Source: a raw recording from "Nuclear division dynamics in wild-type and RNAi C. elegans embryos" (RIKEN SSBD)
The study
A collection of 3D time-lapse DIC recordings of early C. elegans embryos, wild type or with one gene silenced by RNAi, made to measure nuclear division dynamics.

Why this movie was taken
It is one recording of many, here of one embryo after RNAi of R08D7.2; wild-type (N2) embryos were filmed in the same way. It was not chosen for what it shows and may be uneventful. Imaging is label-free DIC, with no fluorescent marker. The six panels are six focal planes of the same embryo, 3.5 µm apart, in reading order, so a nucleus can pass from one panel to the next. There are 180 frames, 40 s apart, from 0 to 119.3 min; time since fertilisation is not recorded. Scale 0.158 µm per pixel. Anterior is not marked. Each frame was shrunk and divided by its median brightness, so overall brightness changes cannot be read. 22 frames are missing and appear black. Anything between or outside the planes may be missed.

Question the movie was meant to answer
When and where do nuclei divide in an early embryo after R08D7.2 is silenced, and does this differ from wild type?

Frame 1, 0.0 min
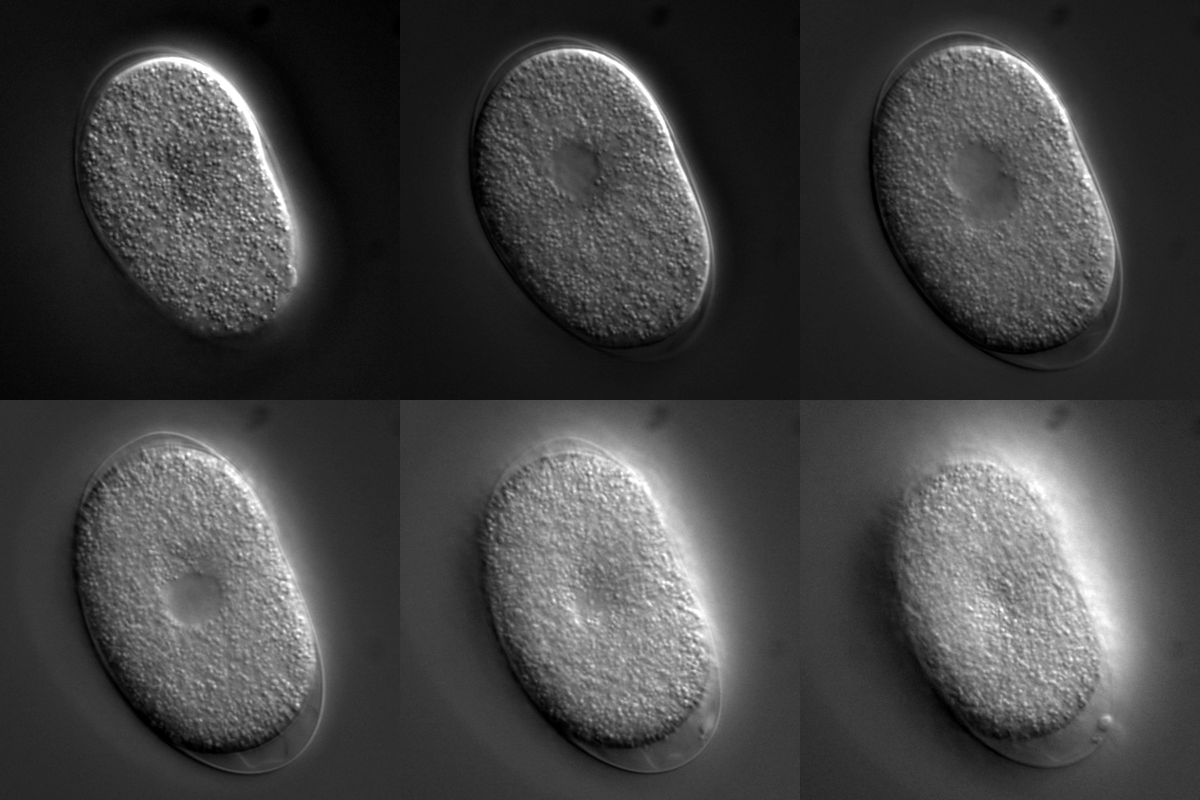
This is a one-cell C. elegans embryo inside its eggshell, and the egg and sperm pronuclei have already met but the first mitosis has not begun. Unlabelled DIC shows the pronuclei as smooth, round areas because they exclude the yolk granules and lipid droplets that roughen the cytoplasm. The two lie against each other near the cell's middle, one in the second and third planes and its partner in the third and fourth, so the pair is tilted through the depth. Both outlines are still distinct, so the nuclear envelopes appear largely intact.

In wild type, sperm-derived centrosomes and their microtubules bring the pronuclei together, then centre and rotate the complex. The envelopes break down, and cortical pulling shifts the spindle posteriorly, giving a larger AB and a smaller P1 that divides later. RNAi depletes maternal R08D7.2 transcript, and the recording asks whether the timing or position of these divisions changes.

The cortex is smooth, with no cleavage furrow. A small body in the space beneath the eggshell at the wider gap could be a polar body, which would tentatively mark that end as anterior. Nothing here is clearly abnormal, though migration and meeting happened before filming.

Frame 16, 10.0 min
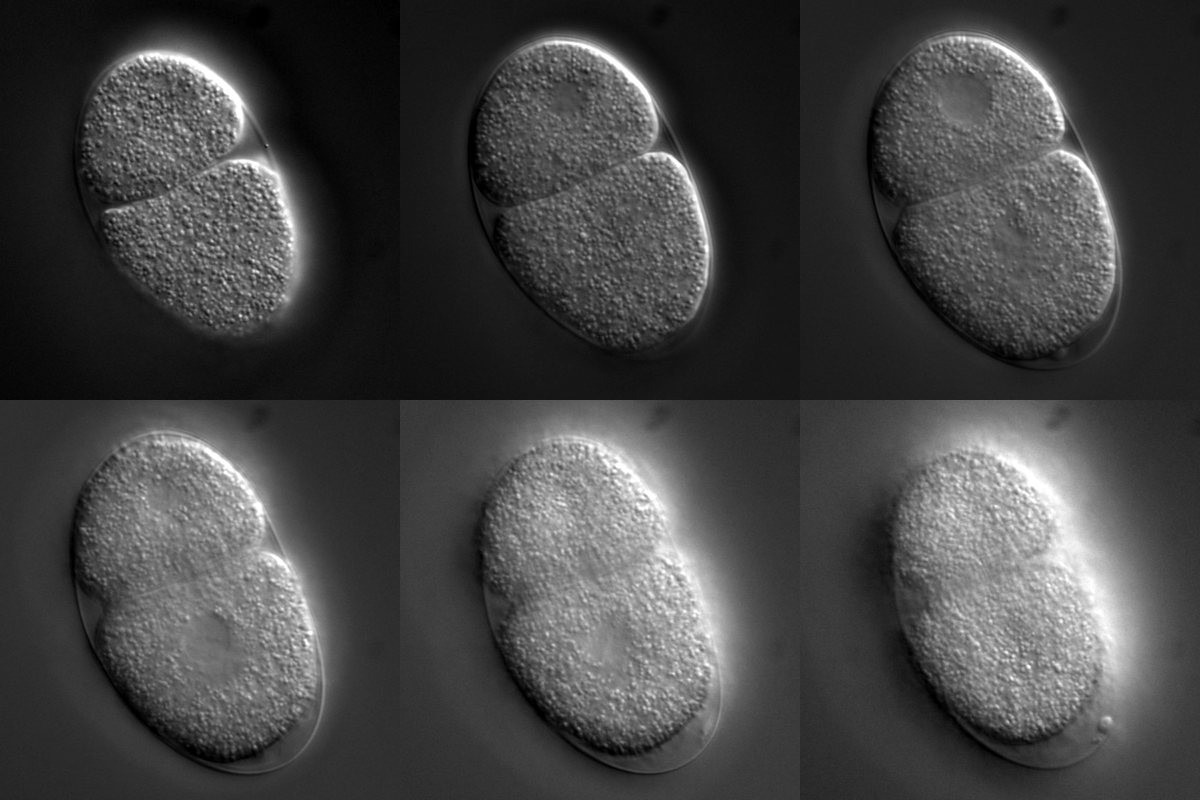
The zygote has completed its first mitosis and cytokinesis, and two interphase-like nuclei have re-formed. The joined pronuclei first shifted toward the cell centre, and their clear areas were gone by 3.3 min, so the envelopes broke down between 1.3 and 3.3 min. Furrows were cutting in from both sides by 5.3 min, and a boundary crossed much of the embryo by 6.7 min. In wild type, the anaphase spindle positions this RhoA-driven actomyosin ring.

The division is unequal: the daughter beside the presumed polar body is larger. That supports calling that end anterior, so this cell is probably AB and the smaller one P1. Unequal size suggests that PAR polarity and posterior spindle pulling work after R08D7.2 RNAi, though neither is visible here. By 10.0 min, a granule-free nucleus is distinct in P1 and another, less sharply outlined, lies deeper in AB. This sequence resembles wild type; which daughter divides first is the next test.

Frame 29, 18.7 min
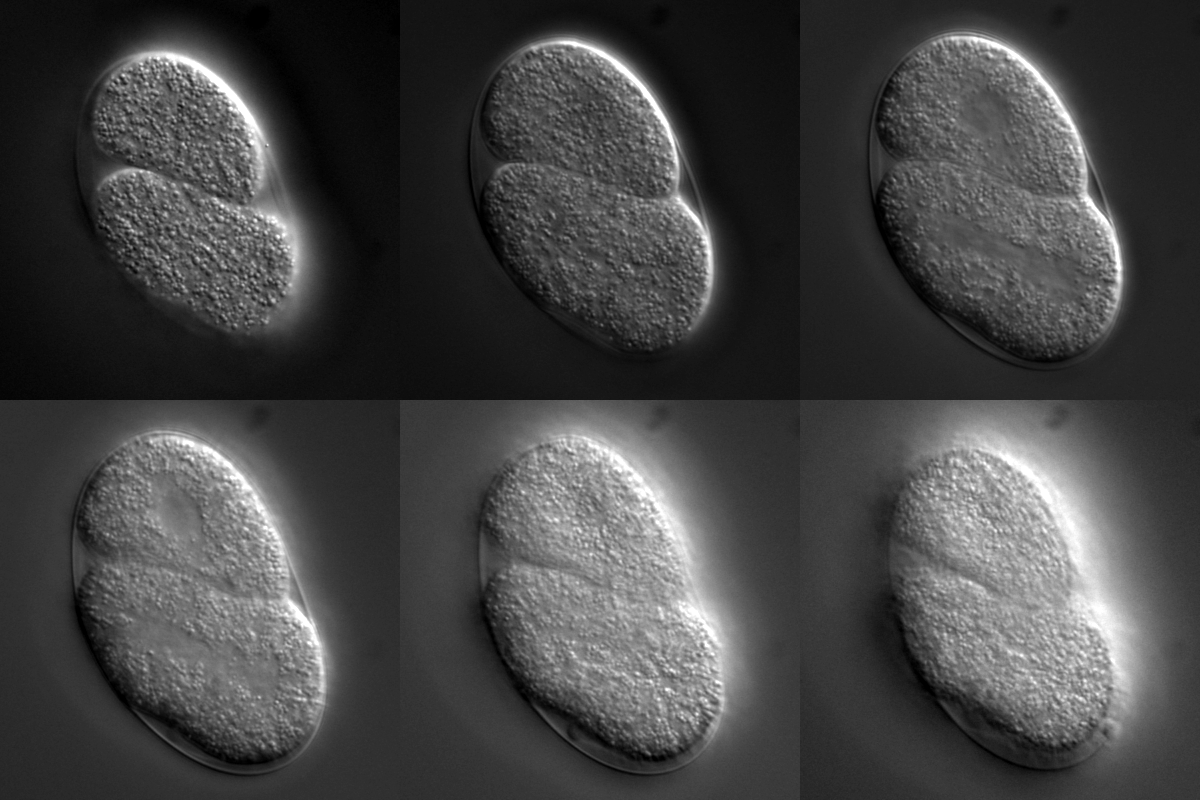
AB enters mitosis first, while P1 stays in interphase or prophase. AB's nucleus rises from the deeper planes and stays round and crisp through 15.3 min as the cell rounds up and bulges into P1. Its outline blurs and shrinks at 16.0 min, and by 16.7 min a granule-poor band across the cell has replaced it, so the envelope broke down at about 16 min and a spindle formed. At 18.7 min the band spans AB obliquely across the embryo's long axis and the cell is stretched along it, which fits anaphase. No clear furrow has formed. P1 still has a clear nuclear area in the third and fourth planes.

The AB–P1 boundary has swung to the opposite tilt since 17.3 min. Probably the elongating spindle is confined by the eggshell and skews, pushing one end of AB past P1. In wild type, the daughter displaced this way becomes ABp.

The larger cell leading supports the AB and P1 identities. In wild type, PAR polarity causes this lag, partly by enriching PLK-1 in AB and through the checkpoint kinase CHK-1 delaying P1, and the size difference itself contributes [PMC7972452]. So far the order resembles wild type.

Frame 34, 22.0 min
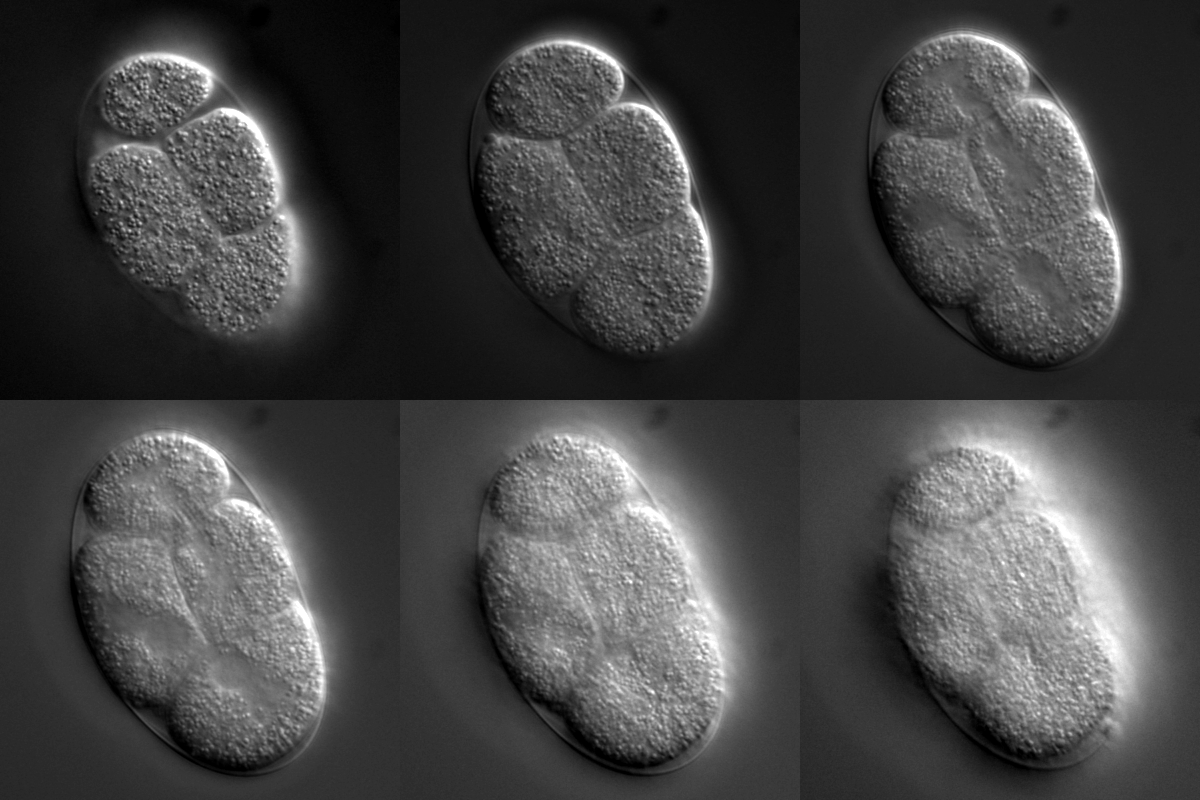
The embryo goes from two cells to four as AB and then P1 divide. AB's furrow cuts in from its outer side at 19.3 min, and a boundary separates its daughters by 20.7 min. P1's nuclear outline is lost between 18.7 and 20.7 min, when a granule-poor band, probably the anaphase spindle, lies along P1's length. P1's furrow appears by 21.3 min, so it trails AB's by about 2 min, close to the wild-type lag.

P1 divides unequally, into a smaller posterior P2 and a larger EMS, so polarity probably persists in this lineage. At 22.0 min a clear strip still joins them in the middle planes, so cytokinesis is probably unfinished there, while clear areas in both AB daughters suggest re-forming nuclei.

The AB daughter touching P2 is ABp, confirming the predicted skew; EMS opposite it marks ventral. In wild type, this contact lets P2's APX-1 activate GLP-1/Notch in ABp. Nothing here clearly departs from wild type.

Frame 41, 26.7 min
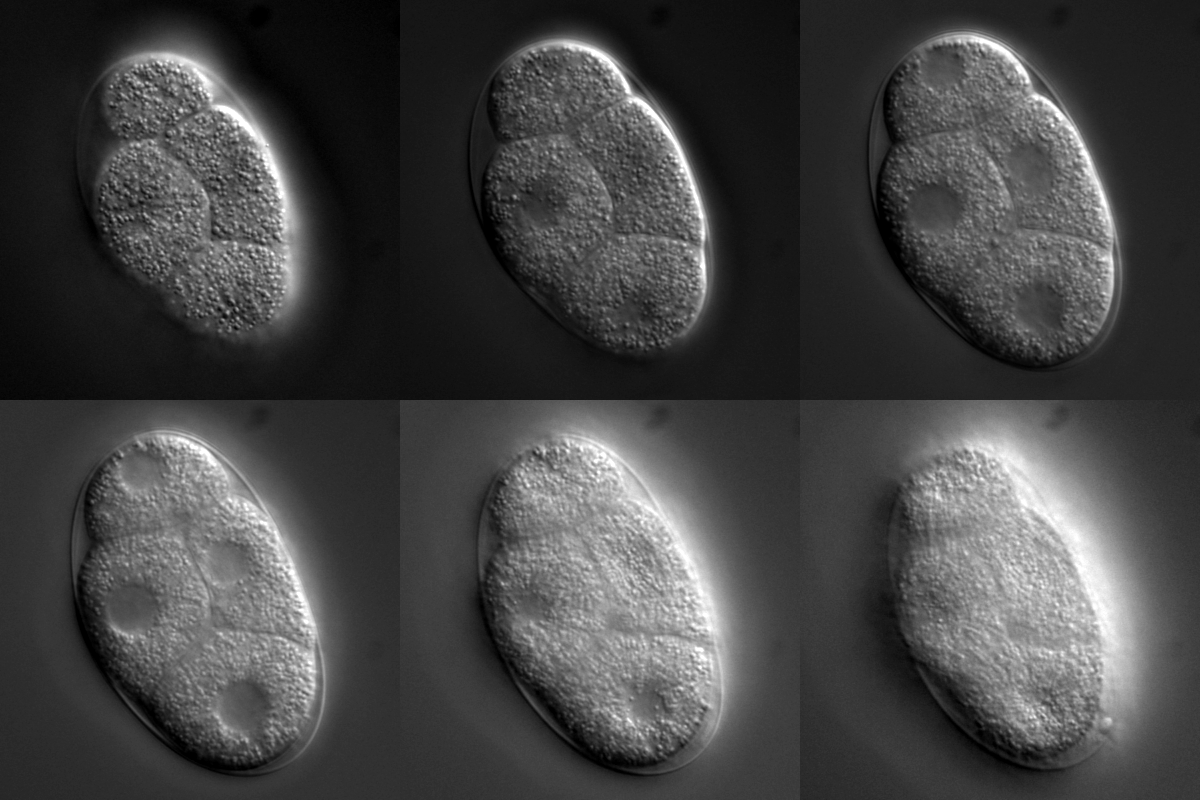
The four-cell embryo is now in interphase: all four cells rebuild nuclei and draw their contacts closer, and none divides. Distinct granule-free nuclei appear first in ABa and ABp by 23.3–24.0 min, then in P2 and EMS by about 24.0–25.3 min. This preserves the AB-before-P1 order. All four nuclei are rounder by 26.7 min, and the AB pair's are largest, probably because they had a head start in importing protein and decondensing chromatin, and probably also because their cells are larger.

The granule-poor strip between P2 and EMS has been replaced by a boundary, so their cytokinesis now looks complete. The clefts flanking ABa close as cells flatten together, probably through cadherin (HMR-1) adhesion and relaxation of mitotic cortical tension. ABp's straight border with EMS becomes convex toward EMS, suggesting a change in relative cortical tension or cell packing; its intact nucleus argues against mitotic entry. P2 keeps touching ABp, so the contact needed for Notch signalling in wild type persists.

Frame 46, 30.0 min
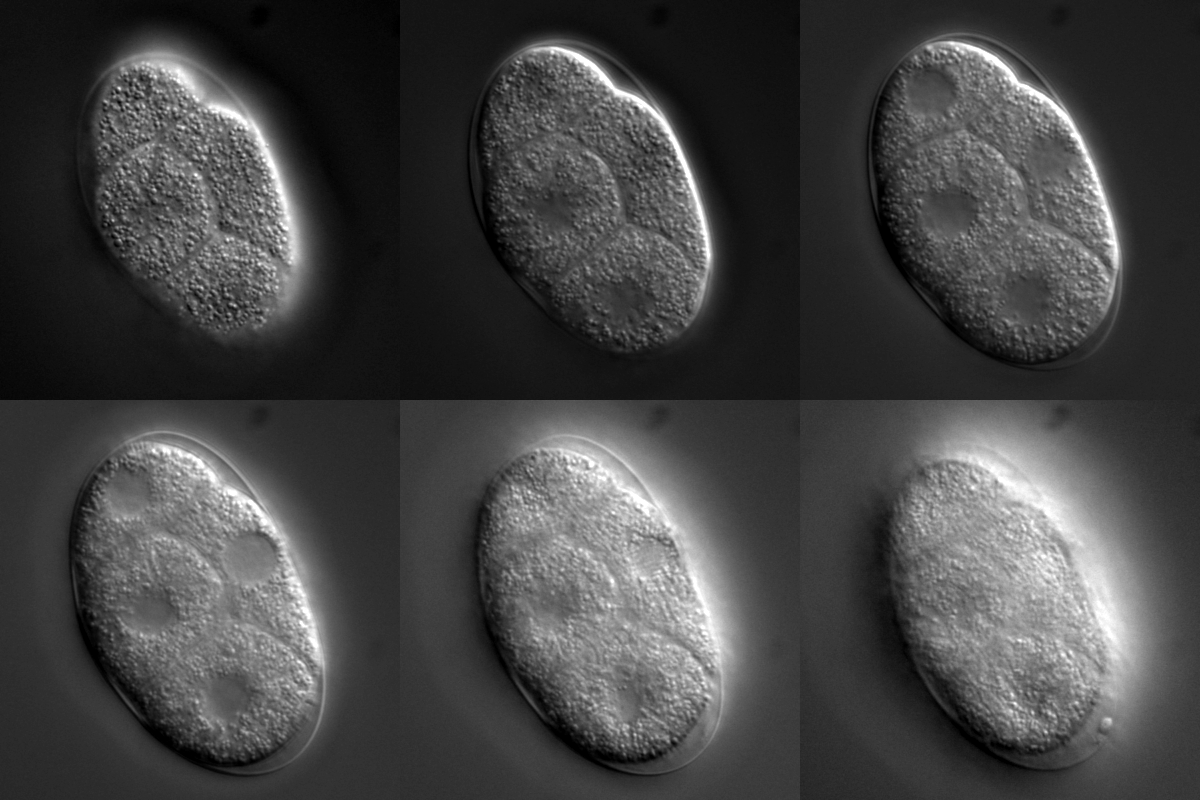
ABa and ABp appear to be moving from interphase into late prophase, while EMS and P2 remain earlier in the cycle. Both AB nuclei are round and crisp until about 28.7 min. By 30.0 min their clear areas are smaller and less sharply bounded, so envelope breakdown is probably imminent or under way. No spindle band is evident, and a shift in nuclear depth could contribute. EMS and P2 keep rounded nuclei, so AB's lead again resembles wild type.

ABp and ABa also bulge further into EMS, making its border with ABa oblique and curved. Mitotic rounding, driven by rising actomyosin cortical tension, probably contributes. EMS's nucleus enlarges and moves outward to lie close to its ventral surface by 29.3–30.0 min. ABp's bulge may displace it, or microtubules may pull it; the frames cannot separate these.

The dorsal notch between P2 and ABp closes, suggesting a broader contact, whereas the P2–EMS notch remains.

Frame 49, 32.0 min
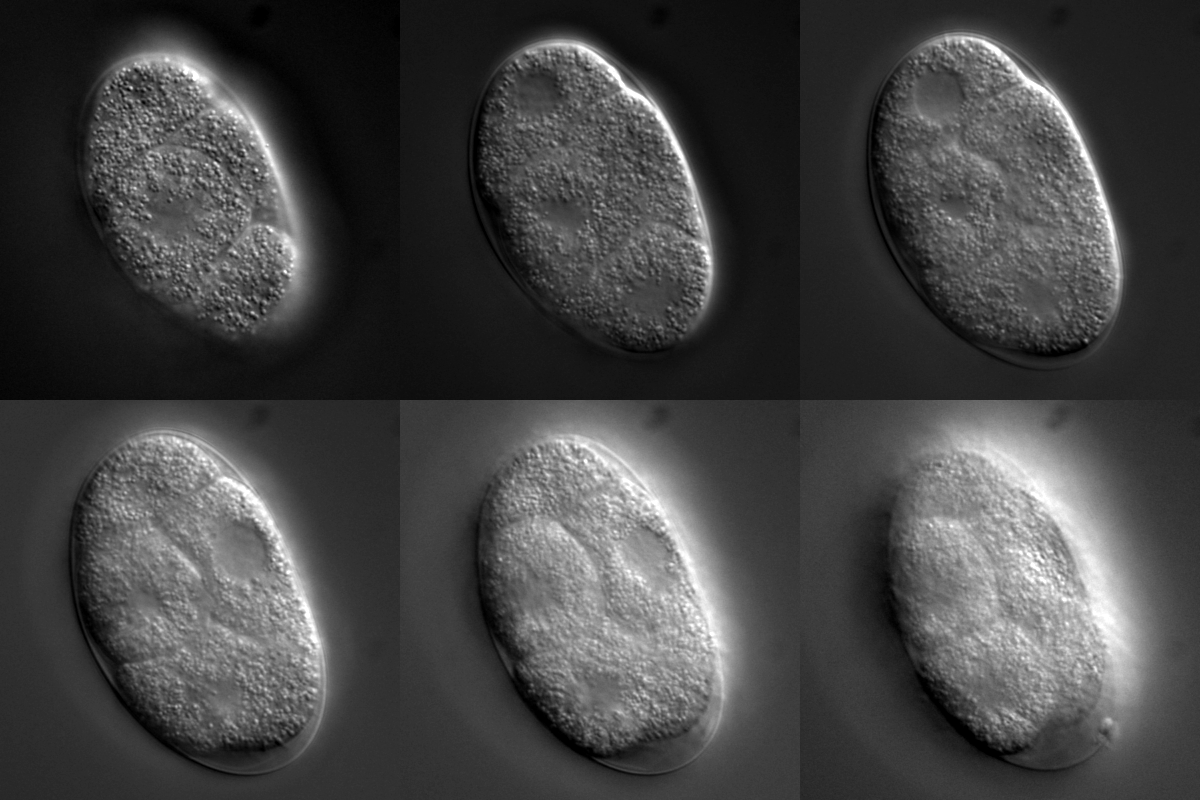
ABa and ABp divide together while EMS and P2 stay in interphase or prophase. The AB nuclei lose their sharp outlines between 30.0 and 31.3 min, confirming envelope breakdown. By 32.0 min each AB cell has granule-poor areas in both shallow and deep planes, with granular cytoplasm between them, so chromosomes have probably separated along spindles running largely through the depth. That fits the transverse, left–right division of wild-type AB daughters. ABp's profile also looks narrower in the middle planes, a possible early furrow, though one facing the viewer is hard to resolve.

Both cells tilt: their shallow halves lie further anterior than their deep halves, and ABa's deep part pulls away from the anterior eggshell. In wild type, chiral actomyosin flows skew these spindles and place the left daughters anteriorly. If the first plane is nearest the viewer, the embryo is seen from its left, so handedness appears normal.

EMS and P2 keep intact, enlarging nuclei, so AB's lead persists.

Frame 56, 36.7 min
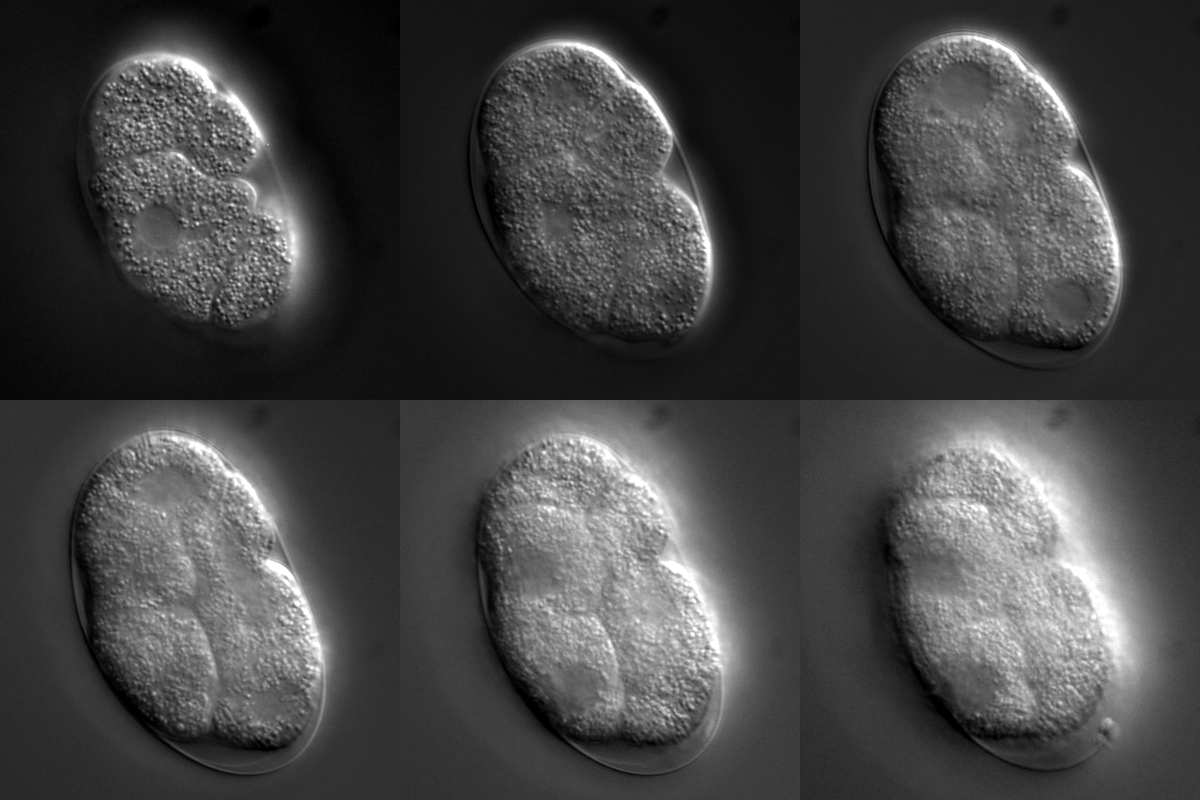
EMS divides while P2 lags, taking the embryo from the four AB granddaughters plus EMS and P2 toward a seven-cell stage. The anterior cleft deepens between ABal and ABar from 32.7 min, and ABpl's small new nucleus grows large and round by 35.3–36.7 min. Clear nuclear areas also appear in ABal and ABar, and less distinctly in ABpr, so both AB divisions appear complete.

EMS keeps its nucleus through 33.3 min, loses it by 35.3 min, and at 36.7 min carries a deep new ventral furrow seen in all planes. The furrow crosses the embryo's long axis, separating posterior E from anterior MS, although its inner end is not clearly closed. In wild type, Wnt and MES-1/SRC-1 signals from P2 orient this spindle and Wnt helps specify E. The orientation fits that, but fate is not visible.

P2's nucleus shifts toward EMS's side and becomes less sharply outlined, so P2 may be approaching mitosis. The AB, EMS, P2 order still resembles wild type.

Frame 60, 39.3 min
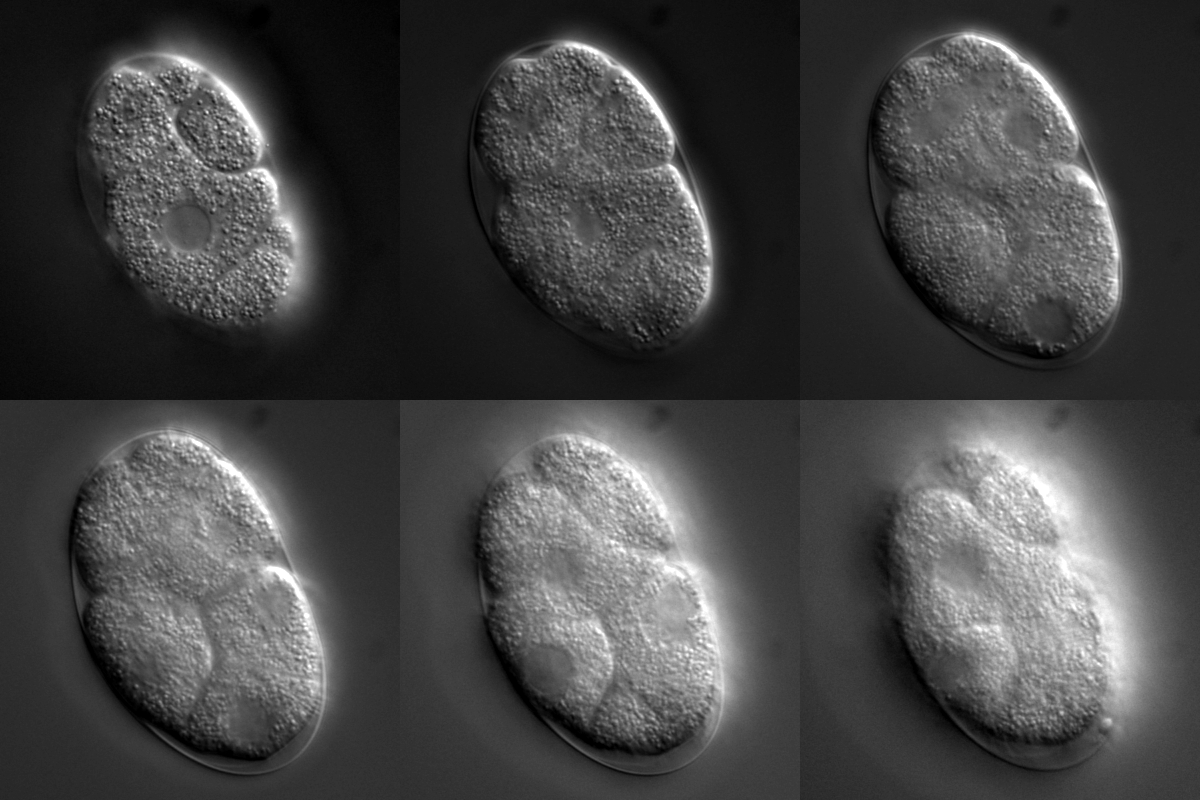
EMS finishes dividing, giving a seven-cell embryo with nuclei re-forming in both daughters, while P2 is itself in mitosis and starts to cleave. The EMS furrow extends into a boundary separating E from MS, and the ventral notch becomes shallower as the daughters probably flatten together. MS's nucleus is visible from about 37.3–38.0 min and large by 39.3 min, when a smaller clear area is distinct in E.

P2's round nuclear area becomes an oblique, elongated granule-poor band by 38.7 min, which fits a spindle. By 39.3 min a shallow notch indents P2's dorsal surface in several planes, and the cell draws back from the deepest plane, exposing ABpr's rounded posterior end. This is most likely P2's own cleavage furrow, appearing about 3 min after EMS's. In wild type P2 also divides a few minutes after EMS, so the lag looks ordinary.

The four AB granddaughters remain in interphase. ABpl's nucleus enlarges and shifts ventrally as its border with ABal tilts, through spreading over its neighbours or an early turn of the whole embryo.

